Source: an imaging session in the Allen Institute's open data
# Held down by familiar pictures: VIP interneurons in a mouse that hardly stopped running

VIP interneurons are best known as the cells of visual cortex that switch on when a mouse runs. This mouse ran for 90% of an hour and covered 1.1 km, with no task to perform and no reward on offer. Against that nearly constant locomotion, its VIP cells showed what else governs them.

Their average activity barely followed speed. It followed the screen. Each flash of a familiar picture nudged most cells down, and when the flashes ended their signal rose fourfold for a minute, although the start of a film later raised it as high. Some pictures allowed far more activity than others, and in a third of the cells this preference clearly grew over seconds of repetition. The mouse took only four long rests. Each ended in a population-wide burst, and during the rests three cells came to life, perhaps because the eye was closed or covered.

## The circuit and the experiment

VIP cells, named for the vasoactive intestinal peptide they make, are inhibitory neurons concentrated in the upper layers of cortex. Other work has established that they mainly inhibit somatostatin interneurons, which inhibit excitatory pyramidal cells and also inhibit VIP cells in return. When VIP cells win this contest, pyramidal cells are freed and respond more strongly. High-contrast stimuli favour the somatostatin side, while weak stimuli and locomotion favour the VIP side (Millman and colleagues, eLife, 2020).

Here 29 VIP cells were followed by two-photon calcium imaging, about 11 times a second, in a six-month-old female mouse. Seven lay in primary visual cortex (V1), 270 µm deep. Fourteen lay in the lateral visual area (LM) and eight in the anterolateral area (AL), at 175 and about 270 µm. Activity is given as fluorescence above baseline, in percent of a cell's resting brightness. This signal follows firing but outlasts it: a response took about half a second to fall by half.

The mouse had been trained to lick for water when a repeating picture changed, and had seen the same eight photographs in 44 earlier sessions. This was its first passive session with them. A picture appeared for 0.25 s every 0.75 s, with grey in between, and repeated at least ten times before changing. The hour held 359 changes and 192 omissions, in which a flash was left out. The mouse had met omissions in only one earlier session. Five minutes of grey screen came before and after, and a film closed the session.

All measurements below come from this one session. No other cell type was recorded, so the mechanisms are inferences.

## A missing flash starts a rise that the next picture cuts short

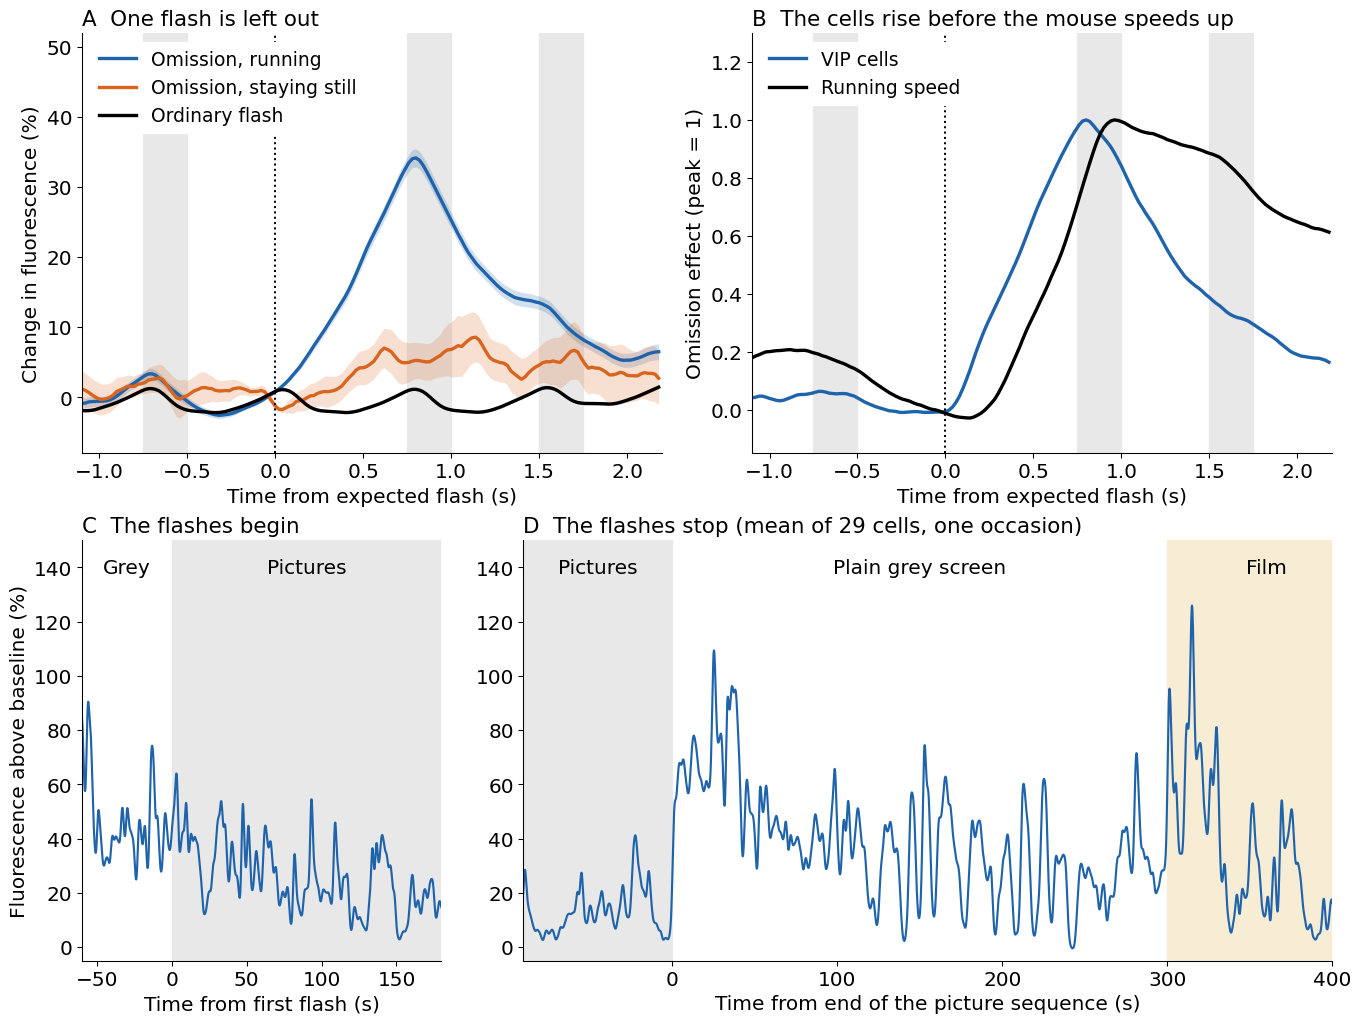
During ordinary repeats the population rose slightly in each grey gap and turned down just after the next picture appeared (panel A; grey bands mark flashes). When the picture failed to come, the rise continued. Of the 29 cells, 26 responded to omissions, by 27% on average over all cells, with a median of 16% and a maximum of 122%. On 88% of omissions the population rose more than it did on 19 of 20 ordinary flashes. This ramp is known from mice performing the task (Garrett and colleagues, eLife, 2020). Here it needed neither licking nor reward.

A few cells were consistently early or late. Among the 14 strongest responders, the time to half height ranged from 0.16 to 0.57 s after the flash was due, and the order held between alternate trials (rank correlation 0.76). It did not follow the hierarchy of areas: median times were about 0.4 s in V1, LM and AL alike. The typical cell peaked at 0.80 s, just after the next picture arrived at 0.75 s.

The end of the hour showed what happens if no picture arrives (panel D). Population fluorescence climbed from 16% in the last minute of flashes to an average of 66% over the next minute, with 28 of 29 cells raised. Speed and pupil size do not explain the plateau. The mouse ran at 52 cm/s for the first 20 s, but the cells stayed as high from 20 to 60 s, when it ran at 37 cm/s, against 39 cm/s before, and its pupil was slightly smaller. Activity then sagged, but it was still 29% after three to five minutes.

The simplest reading is that the omission response is the first second of a release from suppression. Each picture probably recruits somatostatin cells, which cut off a rise that would otherwise go on. Electrical recordings in this task likewise show cortical firing ramping through omissions without a break (Nitzan and Buzsáki, Science Advances, 2025).

Release is unlikely to be the whole story. The first flashes of the hour caused no immediate drop (panel C): the population averaged 44% in the 20 s before them and 43% in their first 20 s, sinking only later. The start of the film lifted it from 27% to 68% for half a minute, as high as the empty screen had. Nor did a cell's omission response reliably predict its plateau (rank correlation 0.26). Each transition happened only once, but part of the plateau may be a reaction to the change of scene.

## The release depends on running more than on speed

The mouse noticed omissions and sped up by about 6 cm/s, which raises the possibility that the cells were merely reporting its legs. Two observations count against this. The cells reached half their peak at 0.40 s and running speed only at 0.64 s (panel B above). The cells also rose as much on the 56 omissions when the mouse slowed down (28%) as on the 94 when it sped up (30%).

Whether the mouse was moving at all mattered greatly. The response averaged 29% during running and 13% on 21 omissions that found the mouse stopped. On 11 of those it set off within a second, and the cells rose by 19%. On the ten when it stayed still they rose by only 6% (panel A), though eight of these fell in long rests, when the eye may have been partly closed. Once the mouse was moving, speed added little: average fluorescence stayed between 17 and 19% from a slow walk to more than 45 cm/s. Over the hour its correlation with speed was just 0.08. In the final grey period, with no pictures and frequent stops, the correlation was 0.32.

The pattern across cells did retain information about locomotion. On held-out data, the 29 cells distinguished running from standing 76% of the time and fast from slow running 70% of the time, where chance is 50%.

A plausible arrangement is that locomotion supplies a steady excitatory drive, nearly saturated at a walk, and that the pictures decide how much of it is expressed. The areas also seem to share a fluctuating input. From one omission to the next, response sizes in V1, LM and AL varied together (correlations 0.28 to 0.38), even after allowing for speed, pupil size and picture.

## The pictures do not hold the cells down equally

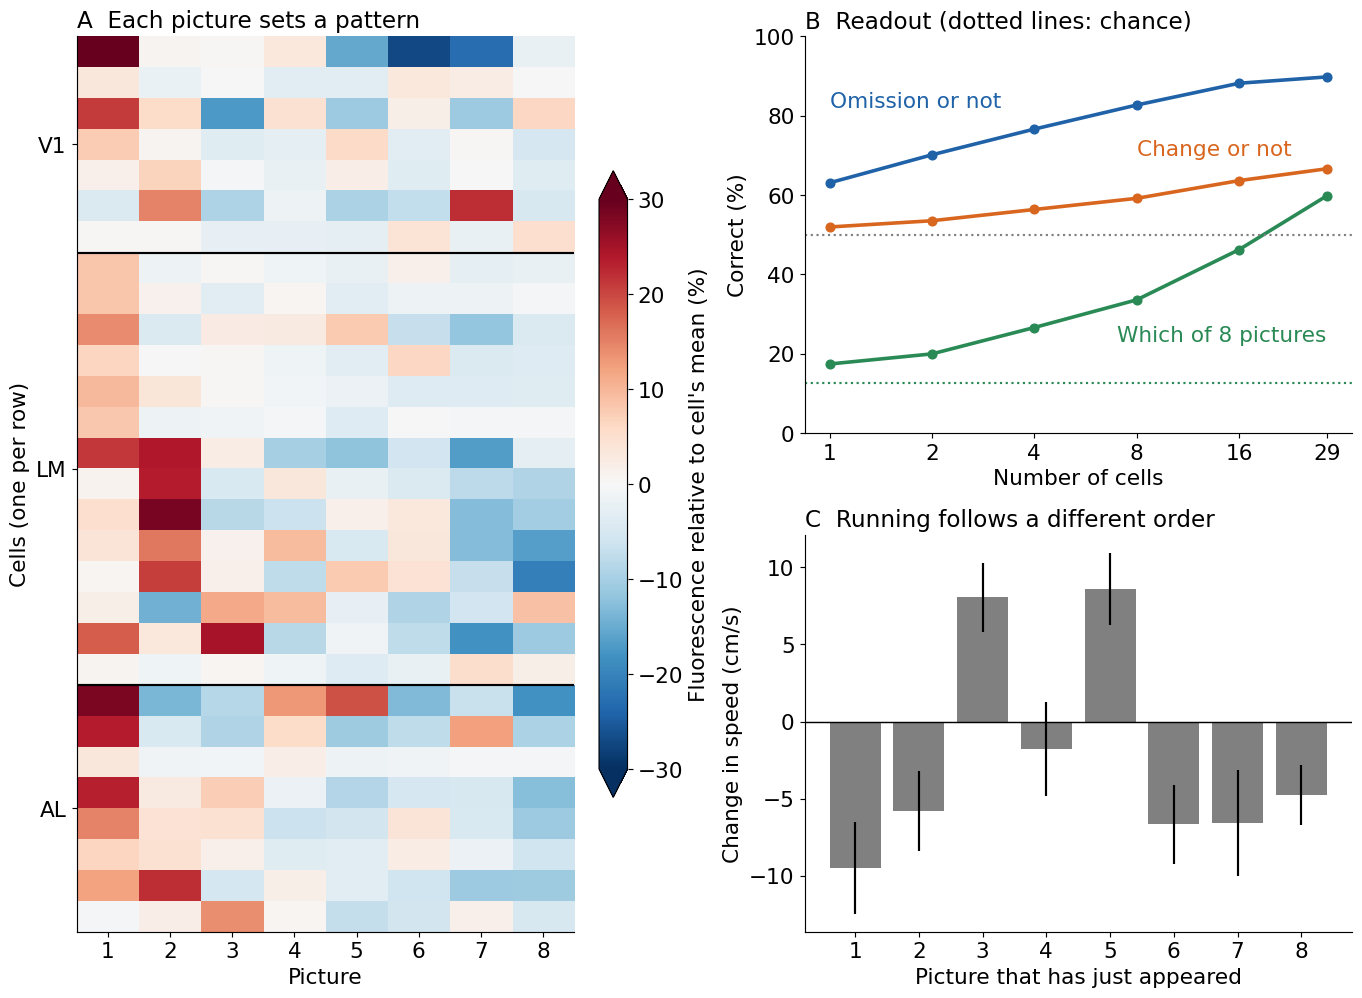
The level at which a cell settled depended on which picture was repeating. This was true of 22 of the 29 cells, and their preferences were lopsided (panel A, with pictures numbered by the average activity they allowed). Twelve of the 22, spread over all three areas, were most active with picture 1. Six more, five of them in LM, favoured picture 2. The population sat at 26% with picture 1 and at 10% with picture 8. Twenty cells showed their preference even late in the grey gap, and 13 still did so after allowing for lingering calcium.

Together the cells identified the picture on 60% of single held-out flashes, from the fifth to the tenth repeat, where chance is 12.5% (panel B). One cell managed 17% on average, eight cells 34% and sixteen 46%, with no sign of a ceiling. Omissions took far fewer cells. Four detected them with 77% accuracy and all 29 with 90%, against a chance level of 50%.

The mouse had its own reactions to the pictures (panel C). It sped up by about 8 cm/s when picture 3 or 5 appeared and slowed by about 6 cm/s for the other six, although nothing was at stake. The cells did not inherit their preferences from this habit. Picture 1 gave the most VIP activity and the strongest slowing. Running, pupil size and gaze together identified the picture only 19% of the time, and the cells still scored 59% with those influences removed.

The extra rise during an omission, by contrast, said little about which picture was missing. Its size did not differ reliably among pictures, and its pattern identified the picture only 19% of the time. This largely agrees with the report that VIP omission signals are not specific to the stimulus (Najafi and colleagues, iScience, 2025). These cells seem to carry a picture-specific standing level with a mostly generic release on top.

One guess is that pictures 1 and 2 have little contrast in the part of the visual field these cells serve, and so recruit less inhibition. They might instead excite the cells more. The photographs were not available to check either idea.

## Some cells register a new picture at once, and others build up over seconds

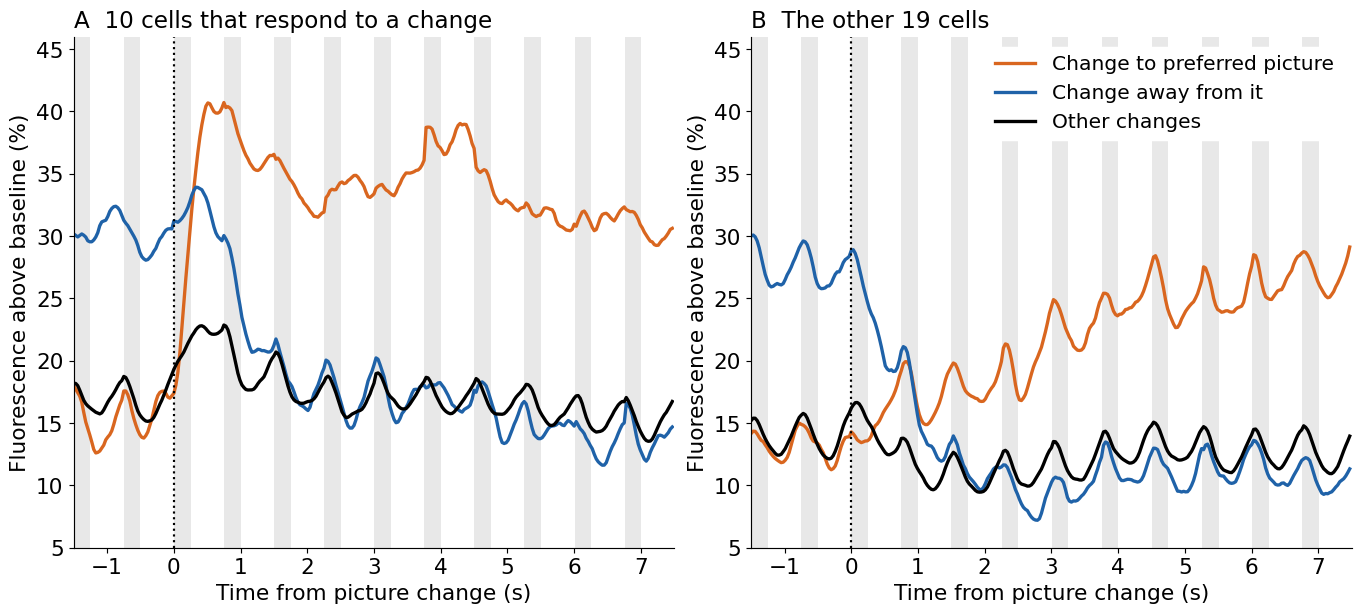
Ten cells, four in V1, five in LM and one in AL, responded to the change of picture itself (panel A). Their response was modest, about 10%, but quick, reaching half height in about 0.2 s. It was similar whether the mouse then sped up or slowed down. When the new picture was a cell's preferred one, judged from separate trials, these cells showed 87% of their eventual preference on the first flash and did not grow with repetition. One V1 cell supplied almost half of this effect. Changes were a weak signal overall: all 29 cells detected them with only 67% accuracy, against 50% by chance.

The other 19 cells brightened slowly (panel B). Their fluorescence showed no more than a quarter of its eventual preference on the first flash, a little over half on the third and nearly all on the sixth, about four seconds after the change. With the preferred picture it grew from 17% on the second and third flashes to 26% on the seventh to tenth, and with other pictures by less than two points. Eighteen of the 19 increased, and in ten, all in LM or AL, the growth was reliably greater for the preferred picture. It survived allowance for running and pupil size, though the fast and slow groups may be ends of a continuum.

Much of the slow start is calcium accumulating. Allowing for its half-second decay, these cells already carried about 70% of their eventual preference over the first three flashes. The remaining growth appears real, because slow calcium should make the decline equally slow, and it did not. When the preferred picture was replaced, the extra fluorescence was nearly gone by the third flash.

The population's picture readout improved with repetition, from 25% correct on the first flash to 64% on the tenth, but this gain too probably reflects calcium summing over flashes. When only the fresh signal in each cycle was counted, the first flash was the most informative (34%, against 17 to 25% later).

VIP cells are known to sensitize during a sustained high-contrast stimulus while most somatostatin cells weaken (Heintz and colleagues, Nature Communications, 2022). The same process could be at work here, bridging half-second gaps and specific to the picture. Inhibition recruited by one picture would tire with repetition, and a new picture would call on fresh inputs and restore it. The fast cells may instead receive more direct visual excitation.

## Leaving a long rest sets off a burst

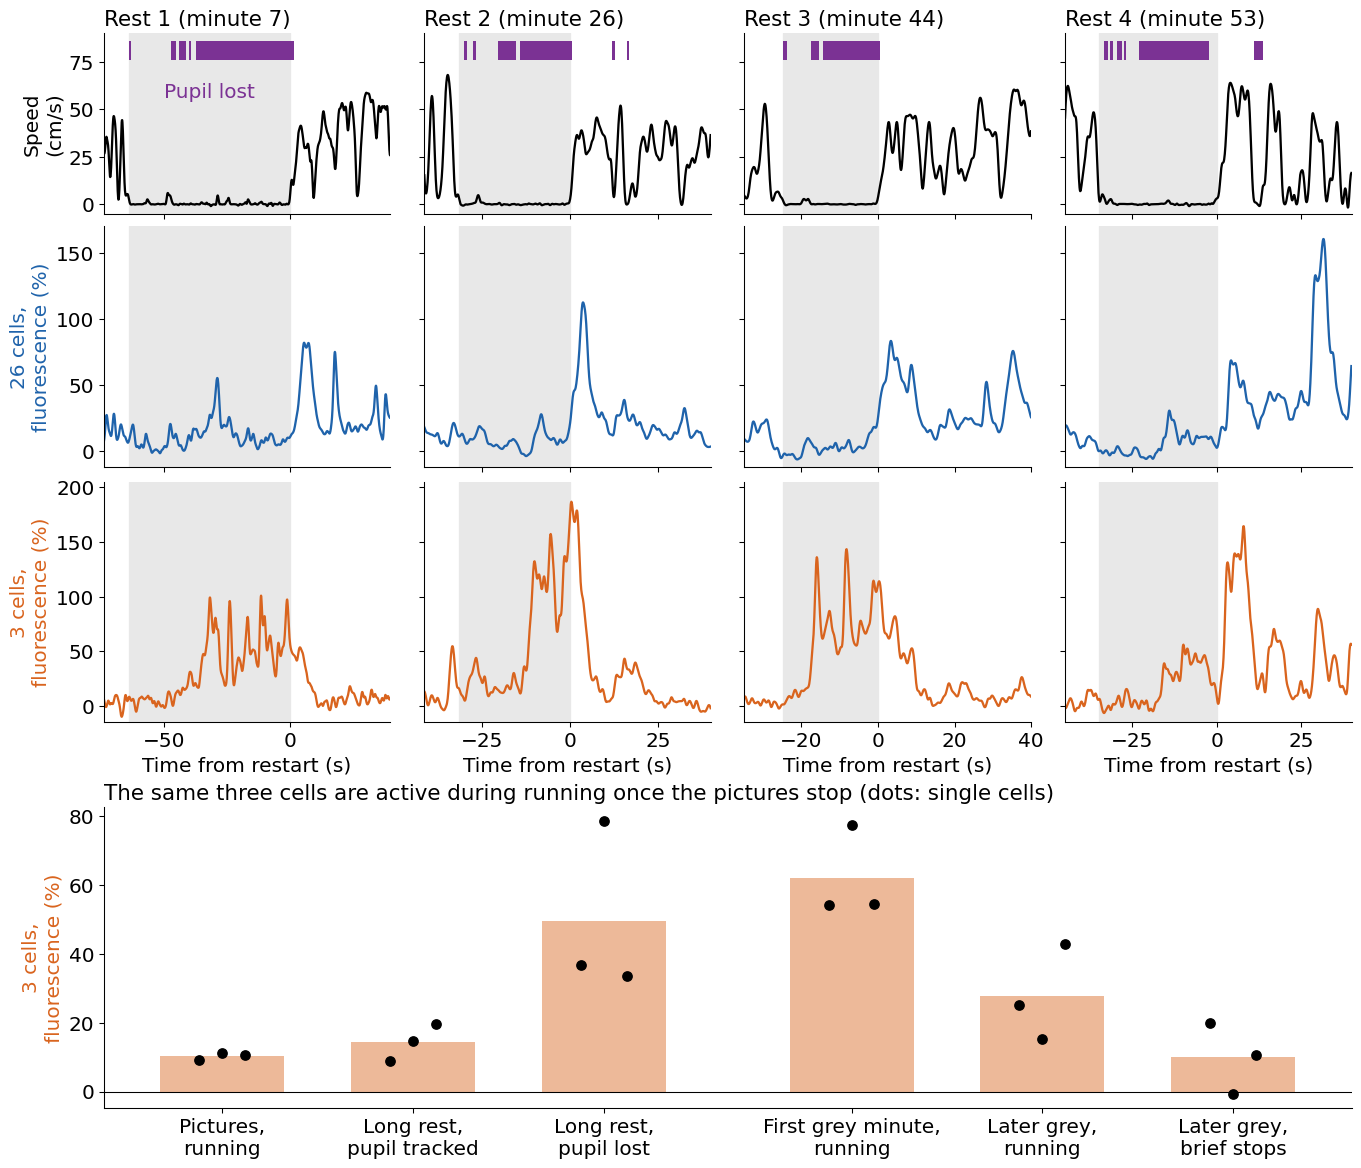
The four long rests lasted 25 to 64 s (grey bands). The pupil narrowed by about a fifth, and for three quarters of the time it could not be tracked (purple bars), so the mouse may have been grooming or partly closing its eye.

Each rest ended with a surge that peaked 4 to 6 s after running resumed (second row). Over the first ten seconds the population averaged 52%, against 18% in ordinary running, and 28 of 29 cells were above their usual level. All four restarts ranked in the top 2% of ten-second stretches in the hour. Restarts after 18 brief stops averaged only 24%, although the mouse reached a similar speed (30 against 34 cm/s). One of them, however, half a minute after the fourth rest, brought the largest burst of the hour.

Movement alone thus does not explain the bursts, which came while the pictures kept flashing. One possible cause is a surge of acetylcholine or noradrenaline, both known to excite VIP cells. Another is the return of vision, since the pupil reappeared within about two seconds of each restart. Four events cannot separate the two.

## Three cells light up in the rests, and also when the pictures stop

During the long rests most cells dimmed, but one V1 cell and two AL cells, all imaged about 270 µm deep, were 19, 21 and 55 points brighter than during running (third row). They came on several seconds or more after the wheel stopped, strongly in three rests and weakly in the fourth, and were also active at the restart. The tissue around them changed by about one point at most.

Stillness itself does not seem to be what drove them (bottom row). They averaged 10% during running, 14% in rests while the pupil was visible and 50% once it was lost. In the first minute after the flashes ended they reached 62% with the mouse running. Later on the grey screen all three were more active during running than during brief stops (28% against 10%).

These three nearly ignored omissions, rising by only 2 to 9%. The trade-off extended across the population: the more a cell responded to omissions, the more it fell during rests (rank correlation −0.58). Cells that are strongly driven during running would have the most to release when a flash is missing, which fits the account above.

One molecular type of VIP cell, marked by the gene for reelin and probably lying in layer 1, is more active in stillness than in running (Bugeon and colleagues, Nature, 2022). These three fit that description poorly. A better guess is that they escape the pictures' suppression over seconds, too slowly for one omission, whether the screen goes blank or the eye closes. Grooming could also drive them.

## An unrewarded hour does little to wear the signals down

The omission response during running was 29, 32, 29 and 25% in successive quarters of the hour. The mouse's own reaction followed a different course. It did not speed up after omissions in the first quarter, and did so by 5 to 7 cm/s thereafter. The cortical response was therefore in place before the behavioural one appeared. Picture preferences also lasted: the patterns of the first 20 minutes identified pictures in the last 20 with 49% accuracy.

Individual cells appeared to strengthen or fade, but this should not be taken for learning. Their resting brightness changed to between 0.4 and 2.5 times its early value, most likely because the focal plane drifted, and their response sizes changed in step (rank correlation 0.65). The 13 cells with the steadiest brightness gave the same omission response, 24%, in the first and last quarters.

Such stability is what one would expect if the response arises from the standing balance between a locomotor drive and inhibition recruited by pictures. If VIP cells acted here as they do in other experiments, pyramidal cells in this running mouse were least restrained when an expected picture failed to come, when the flashes ended or the film began, and just after the animal roused itself from a rest.

